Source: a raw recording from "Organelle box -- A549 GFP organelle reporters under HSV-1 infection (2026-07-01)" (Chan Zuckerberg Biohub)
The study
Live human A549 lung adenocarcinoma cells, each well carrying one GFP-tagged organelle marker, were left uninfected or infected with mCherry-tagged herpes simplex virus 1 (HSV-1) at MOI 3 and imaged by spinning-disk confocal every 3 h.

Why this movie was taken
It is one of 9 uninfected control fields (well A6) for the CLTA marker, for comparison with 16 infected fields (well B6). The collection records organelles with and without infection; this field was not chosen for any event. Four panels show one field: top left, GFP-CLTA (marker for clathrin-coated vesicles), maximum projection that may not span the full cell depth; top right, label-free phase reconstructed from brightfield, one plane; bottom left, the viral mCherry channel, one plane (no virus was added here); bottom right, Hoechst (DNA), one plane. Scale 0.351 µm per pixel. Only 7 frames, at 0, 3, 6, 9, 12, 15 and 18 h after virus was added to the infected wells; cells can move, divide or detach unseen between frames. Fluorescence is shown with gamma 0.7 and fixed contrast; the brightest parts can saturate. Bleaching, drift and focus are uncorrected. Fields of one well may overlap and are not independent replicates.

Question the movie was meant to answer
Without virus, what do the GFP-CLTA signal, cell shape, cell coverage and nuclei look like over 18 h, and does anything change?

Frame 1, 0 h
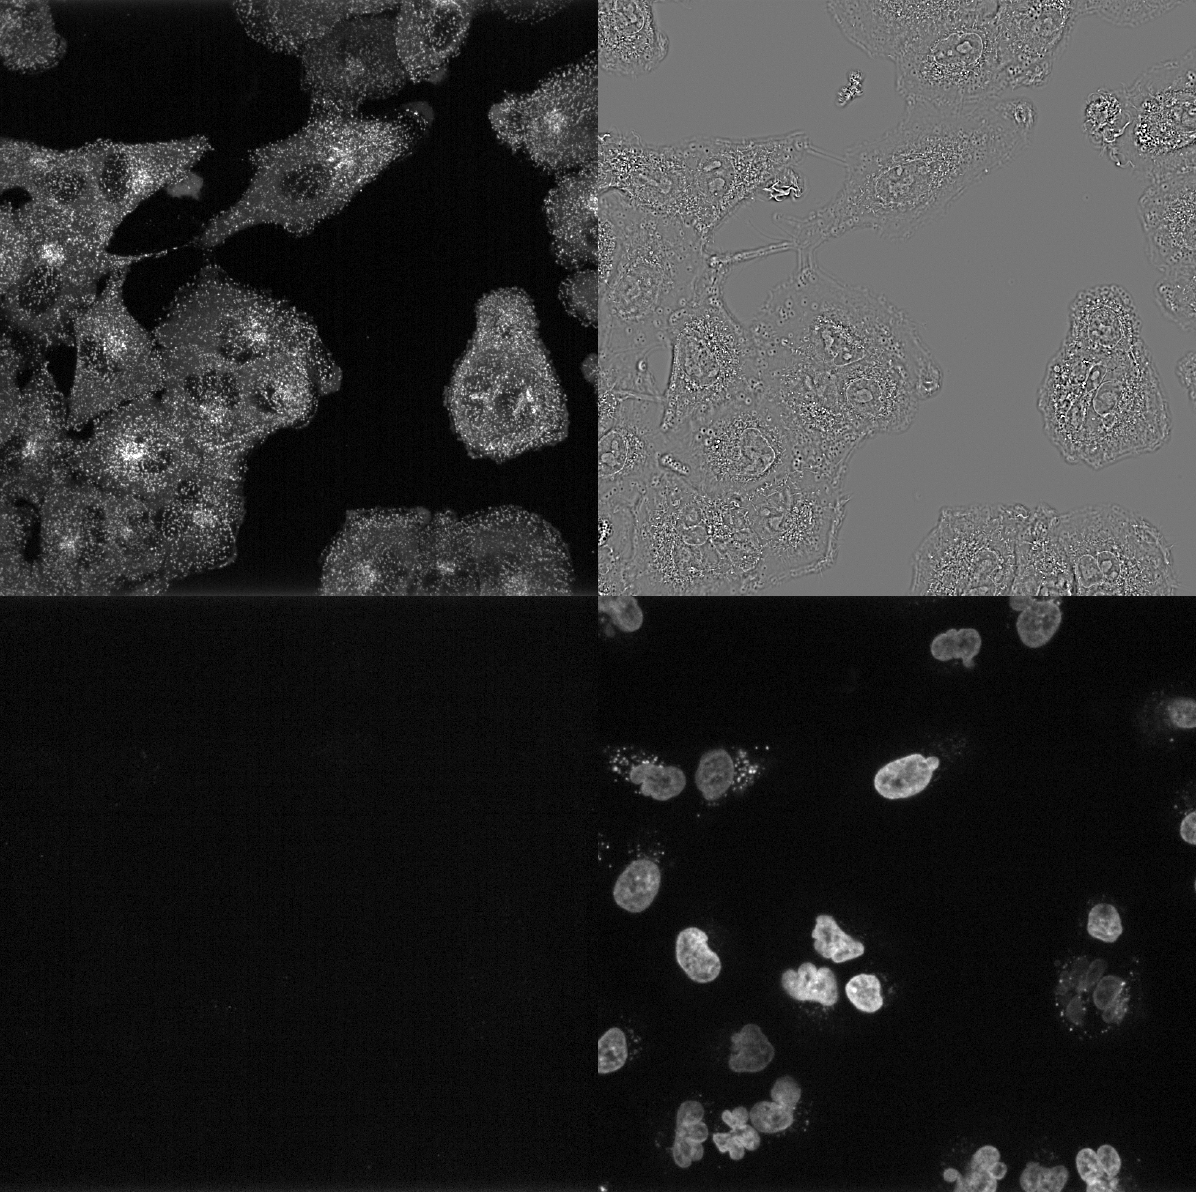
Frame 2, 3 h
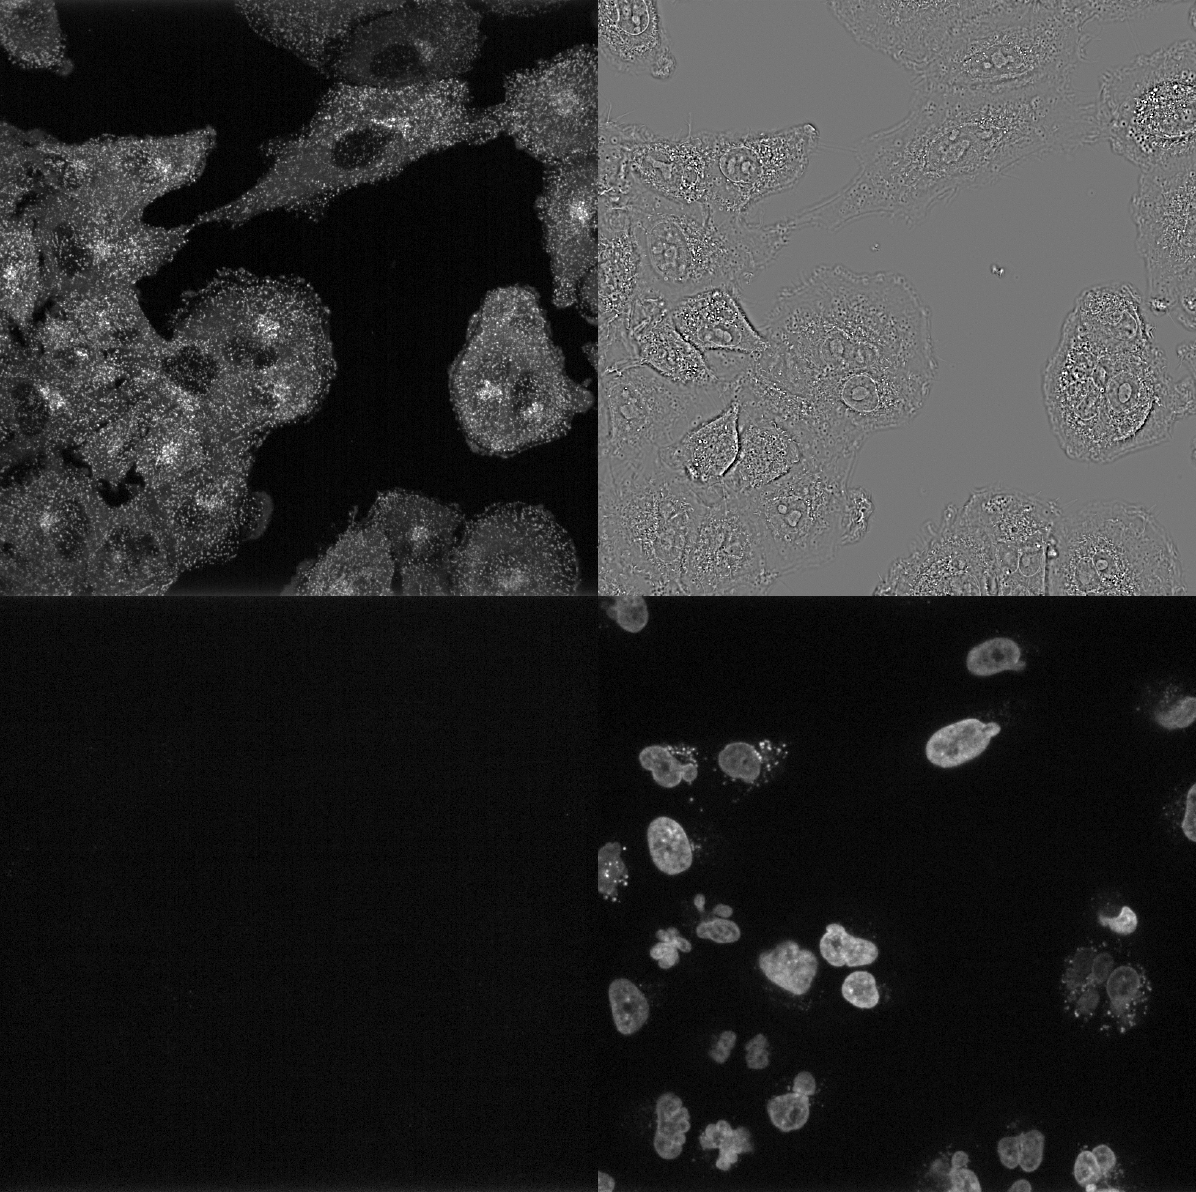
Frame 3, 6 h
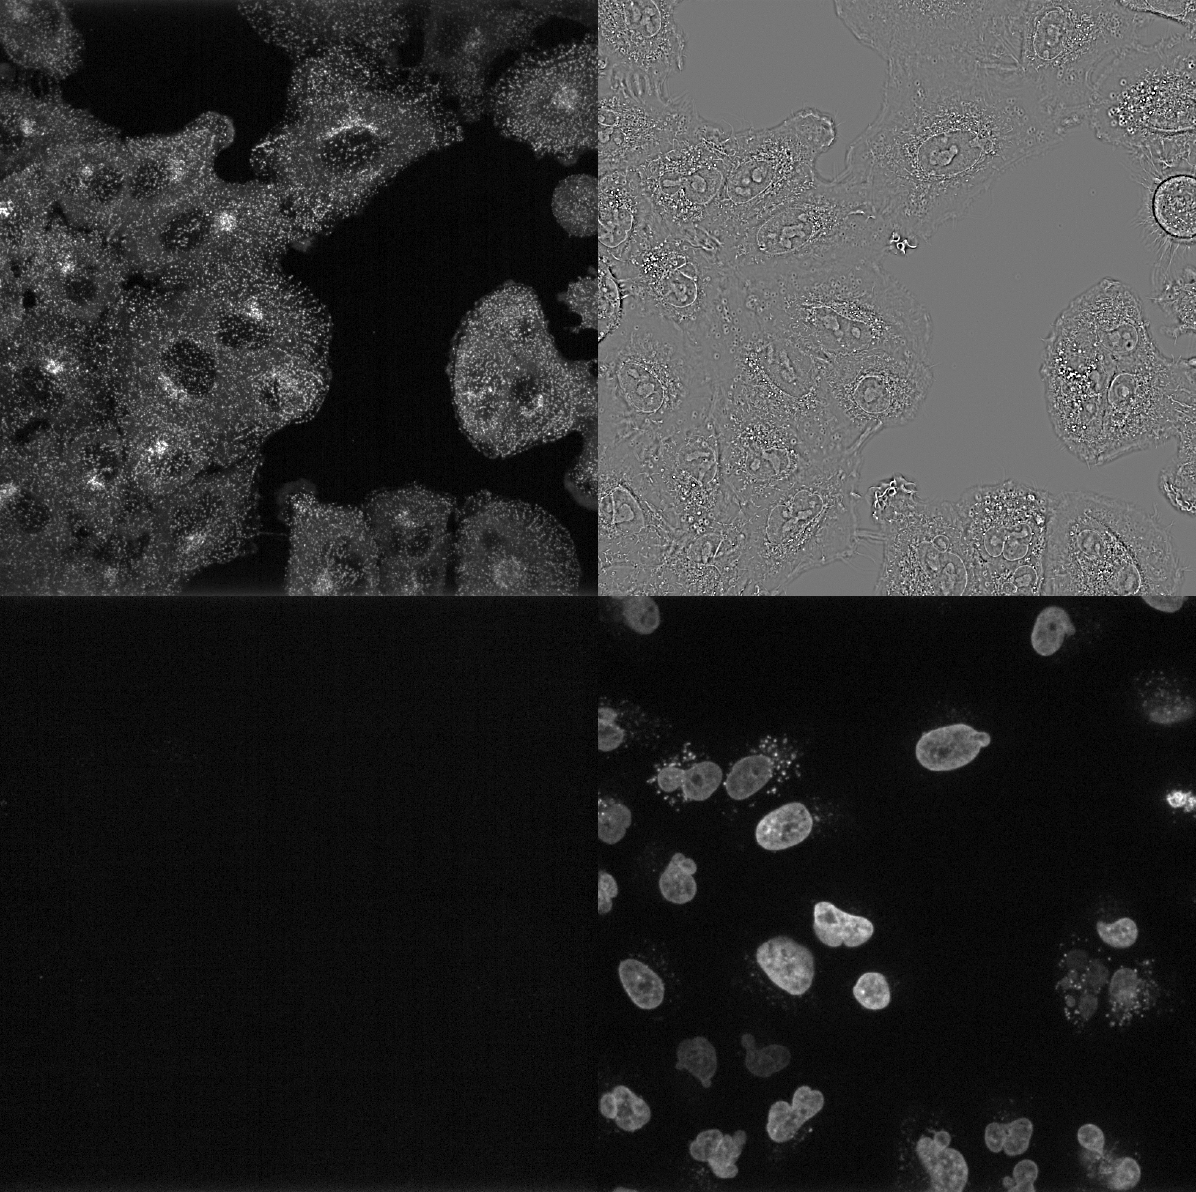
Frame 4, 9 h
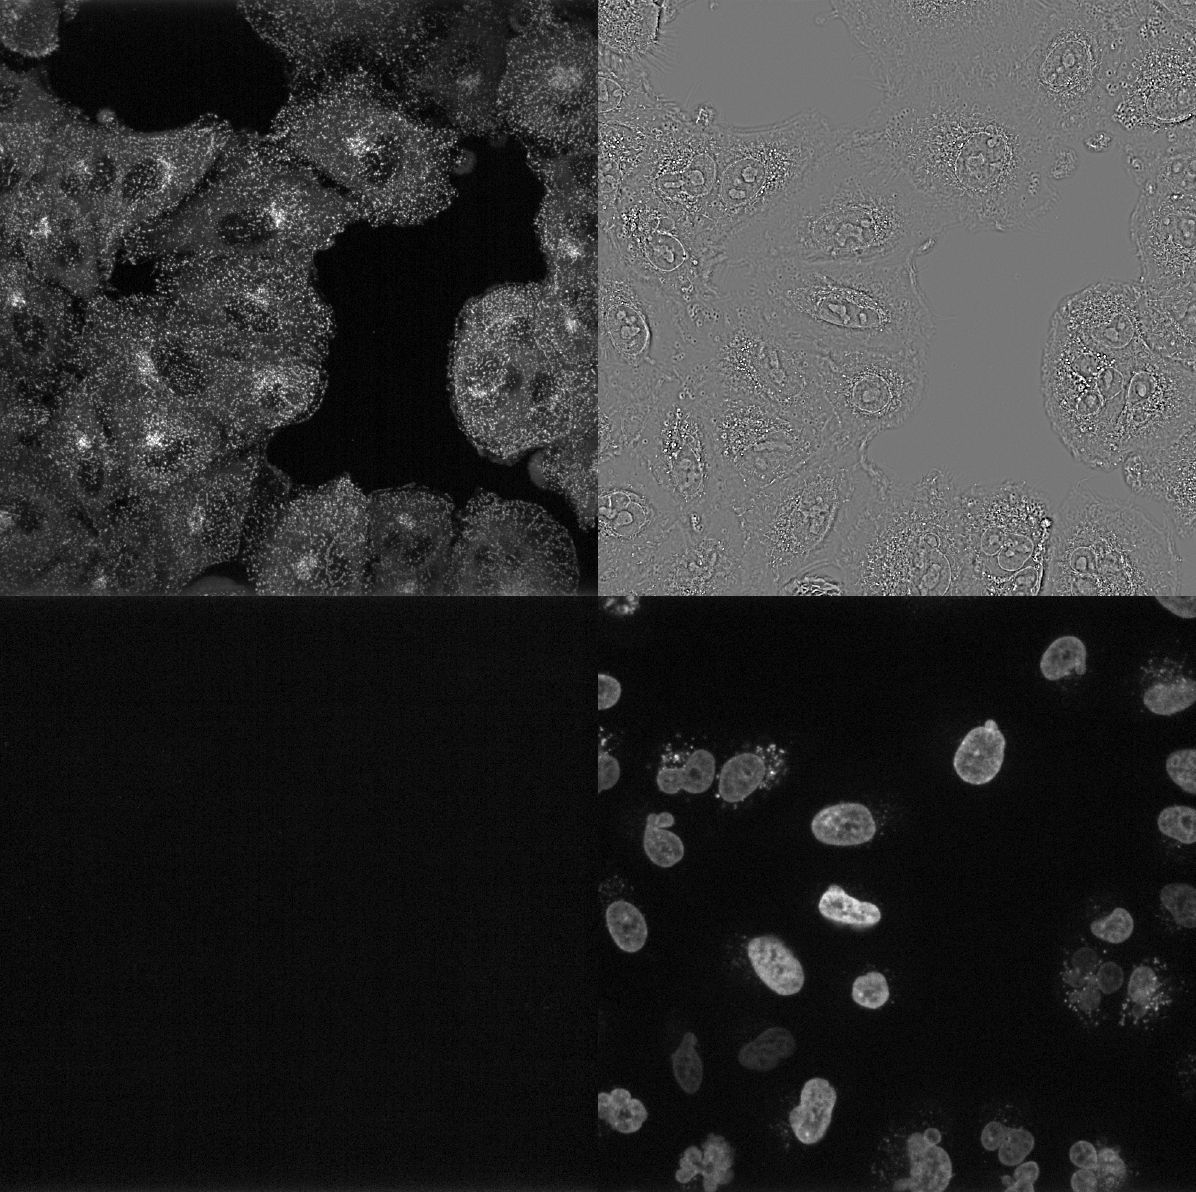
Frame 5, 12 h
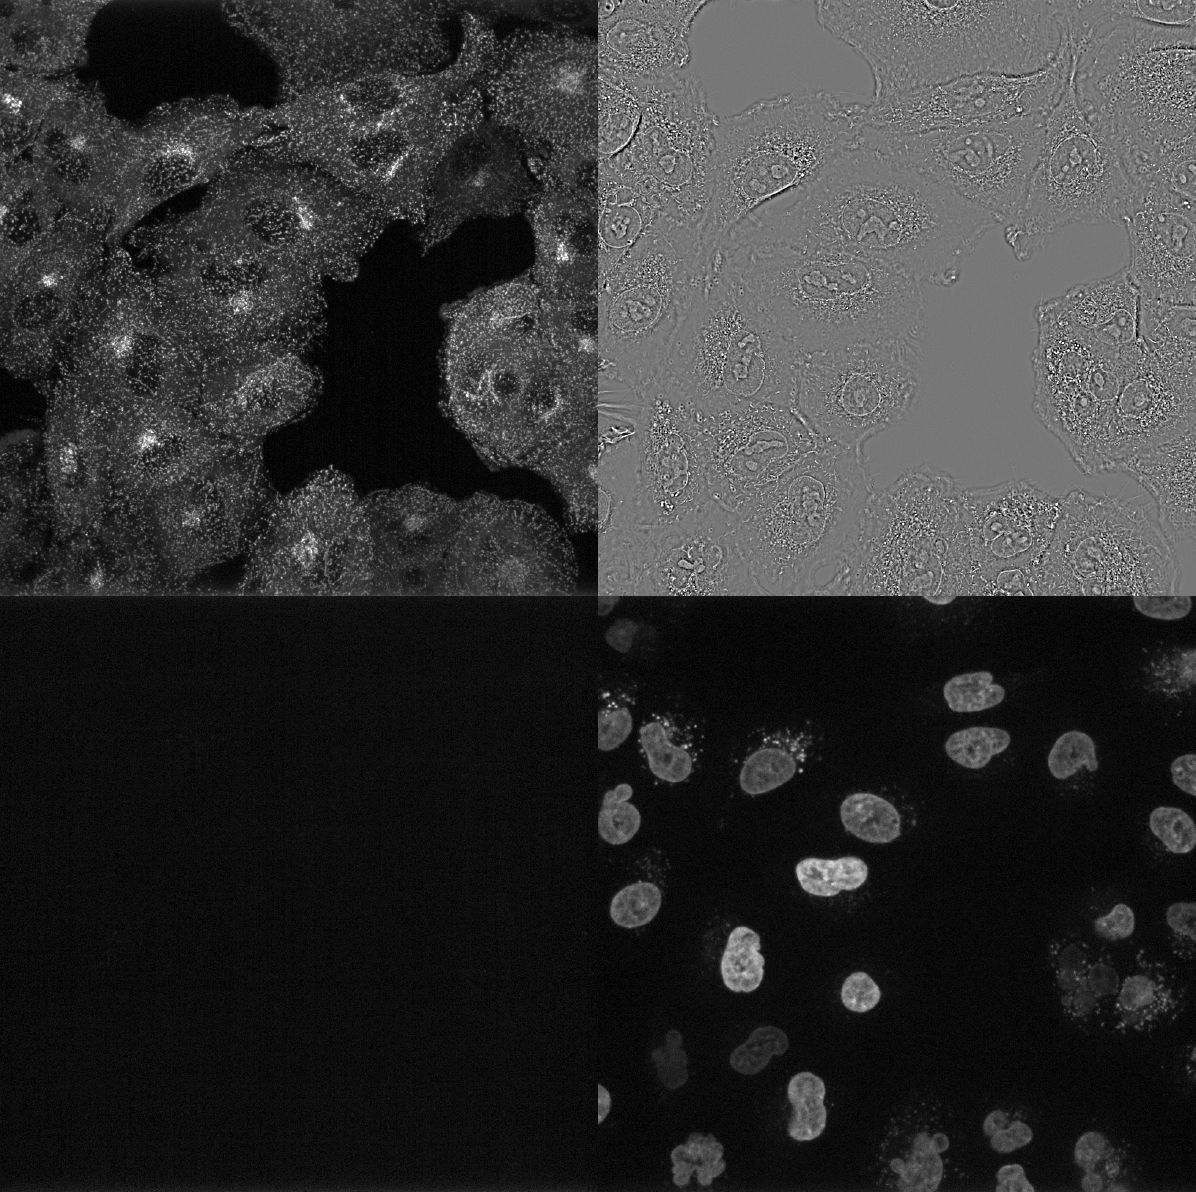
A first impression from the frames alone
Low nuclear Hoechst looks like a lineage trait that passes through division. Seen: at 0 h one island nucleus is clearly dimmer than the bright nuclei just above it. By 3 h a close pair of small nuclei lies in its place. From 6 to 18 h both presumed daughters are among the dimmest in the field, while the bright cluster nearby stays much brighter. Field-wide bleaching or uneven illumination over so short a distance would not easily keep this contrast between close neighbours. Established: Hoechst can be pumped out by ABCG2-type transporters, and Hoechst-low 'side population' cells are known in A549 cultures. Inference: the mother may have had high efflux or low dye uptake and passed that state to both daughters. Lower ploidy, flatter nuclei or a different focal height are plainer explanations. The notes report only the median Hoechst fall, not this persistent difference between neighbouring lineages.

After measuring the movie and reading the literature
Dim nuclei divide into even dimmer ones
In 13 of 13 cell families followed for at least 6 h, daughter nuclei carried a DNA-dye brightness of 0.35-0.70 of their mother's whether she started dim or bright, which fits dye being shared out at division, although the single-plane images cannot prove that or exclude dye pumping.

No test here can name the cause: that needs z-integrated dye, a fixed DNA stain and an efflux inhibitor.

What the first reader saw is real. A dim nucleus divides between 0 and 3 h; phase shows the new boundary, and each daughter gains its own CLTA focus by 6 h. Mother and daughters rank 1-5 from dimmest among 16-24 measured nuclei throughout, beside neighbours that start 4-5 times brighter.

The pattern is general in the cells counted. I linked 16 divisions by hand in three uninfected fields of one well. In 13 of 13 followed for at least 6 h after the mother's last frame, daughters' mean is 0.35-0.70 of hers. Three more were seen only at 3 h, still compact, at 0.79-0.89. Non-dividing nuclei keep 0.91-0.95 over 6-12 h. Bright mothers drop as dim ones do (347 to 146 and 193), so the dimmest daughters come from dim mothers (rho 0.86). Sisters are much more alike than other nuclei in the same field (p = 0.0001).

I favour sharing of bound dye at division with incomplete replacement. Straight after division the pair holds the mother's signal (median 1.01, range 0.65-1.25), and in 12 daughters measured at both times the mean falls further, from 0.57 at 6 h to 0.47 at 12 h. But several measurements count against simple dilution. The focal lineage regains integrated signal, reaching 1.51 times the mother's by 18 h. Five of 12 later-followed daughters rise. The cohort's integral per daughter, 0.34, is below the 0.5 that sharing alone predicts. DNA halving and re-replication, flattening and leakage may all contribute.

A heritable efflux state is not needed. Dim non-dividing nuclei do not fade faster than bright ones (0.92 and 0.95 over 6 h, p = 0.5). It is not excluded: sisters are alike beyond the mother's level (p = 0.016), and a steady low level would look stable.

Could the data handling produce this? Hoechst is one plane, not a projection, so flattening or height after division could supply part of the fall and much of the scatter. Gamma was undone, and bleaching cannot single out daughters. The 3 h gaps and manual links leave room for identity errors.

In print, summed Hoechst of daughters is used to read mother ploidy (PMC6123973), retention after washing is known (PMC4916289), and A549 side populations are known from flow cytometry (PMC2234429). I found no tracked Hoechst lineages in A549; that is the only addition. The practical point: single-plane Hoechst brightness here should not be read as DNA content or health without division history.

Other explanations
1. Ordinary halving of DNA (G2 mother to G1 daughters), about 20% as the main cause. For: integrated signal halves, and the focal lineage rises again by 18 h. Against: concentration should barely change, yet mean falls to about half in all 13 and in the 12-daughter cohort keeps falling to 0.47 by 12 h.
2. Flatter daughters or focal height in a single plane, about 10% as the main cause and a probable contributor. For: integrated falls below 0.5 per daughter; non-dividing nuclei scatter widely (quartiles 0.77-1.08 over 6 h). Against: the step is tied to division in 13 of 13.
3. Heritable high efflux or low uptake, about 10% as the main cause of the low level. For: level persists through division, sisters are alike beyond the mother's value (p = 0.016, weaker than with cross-field pairing, p = 0.0016), A549 side populations are published. Against: dim non-dividing nuclei do not fade faster (6 h 0.92 dim, 0.95 bright, p = 0.5; 9 h 1.01 and 1.03), and bright lineages drop as well. A steady low level with dye in the medium would pass both tests, so it is not excluded.
4. Lower ploidy of the focal lineage: untestable here, and could explain why the mother starts dim; her nuclear area is ordinary.
5. Global bleaching, shading, saturation or display scaling: rejected as the cause. About 5% for others.

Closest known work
Nearest opened: PMC6123973 (passages): integrated Hoechst in live cells, daughters summed to report mother ploidy, efflux varying by cell type. Same: daughters' integrals sum to the mother's. Differs: dye added at the end to saturation, so no carry-over through division. Left as new: only the tracked sister and mother-daughter similarity of Hoechst level in live A549.
PMC4916289 (passages): pre-labelled, washed stem cells keep Hoechst for 28 days, and dye passes to neighbours. Same: long retention. Differs: no lineages; the transfer speaks against strictly conserved dye.
PMC11468280 (passages): days-long imaging with Hoechst left in medium; no lineage analysis in the passages read.
PMC2234429 (passages): A549 Hoechst side population with ABCG2 up; flow cytometry, no lineages.
PMC1977212 (passages): bound Hoechst redistributes with a half-life over 2 h.
Abstracts only: PMC6000669 (5.93% side population in A549, 0.32% with verapamil); PMC6446909 and PMC3759284 (CFSE-type halving per division).

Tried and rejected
Global bleaching: non-dividing nuclei keep 0.91-0.95 over 6-12 h.
Faster loss in dim non-dividing nuclei: not seen. The first comparison (1.06 dim, 0.89 bright over 9 h) was biased by regression to the mean and included daughters; it was replaced by a check.
No recovery of dye after division: not upheld for the focal lineage.
Low Hoechst as a function of nuclear size: rho 0.12, p = 0.34, n = 67.
Clustering of dim nuclei at 0 h: mixed, p = 0.06, 0.55, 0.03, 0.18.
Infected field as low-division control: rejected, infection changes the stain.
Division D2 of the main movie (mother mean 407) was left out because one daughter was lost.
First segmentation merged neighbours and was replaced; one script failed and was rerun. The strict full-length control set had only 8 tracks.

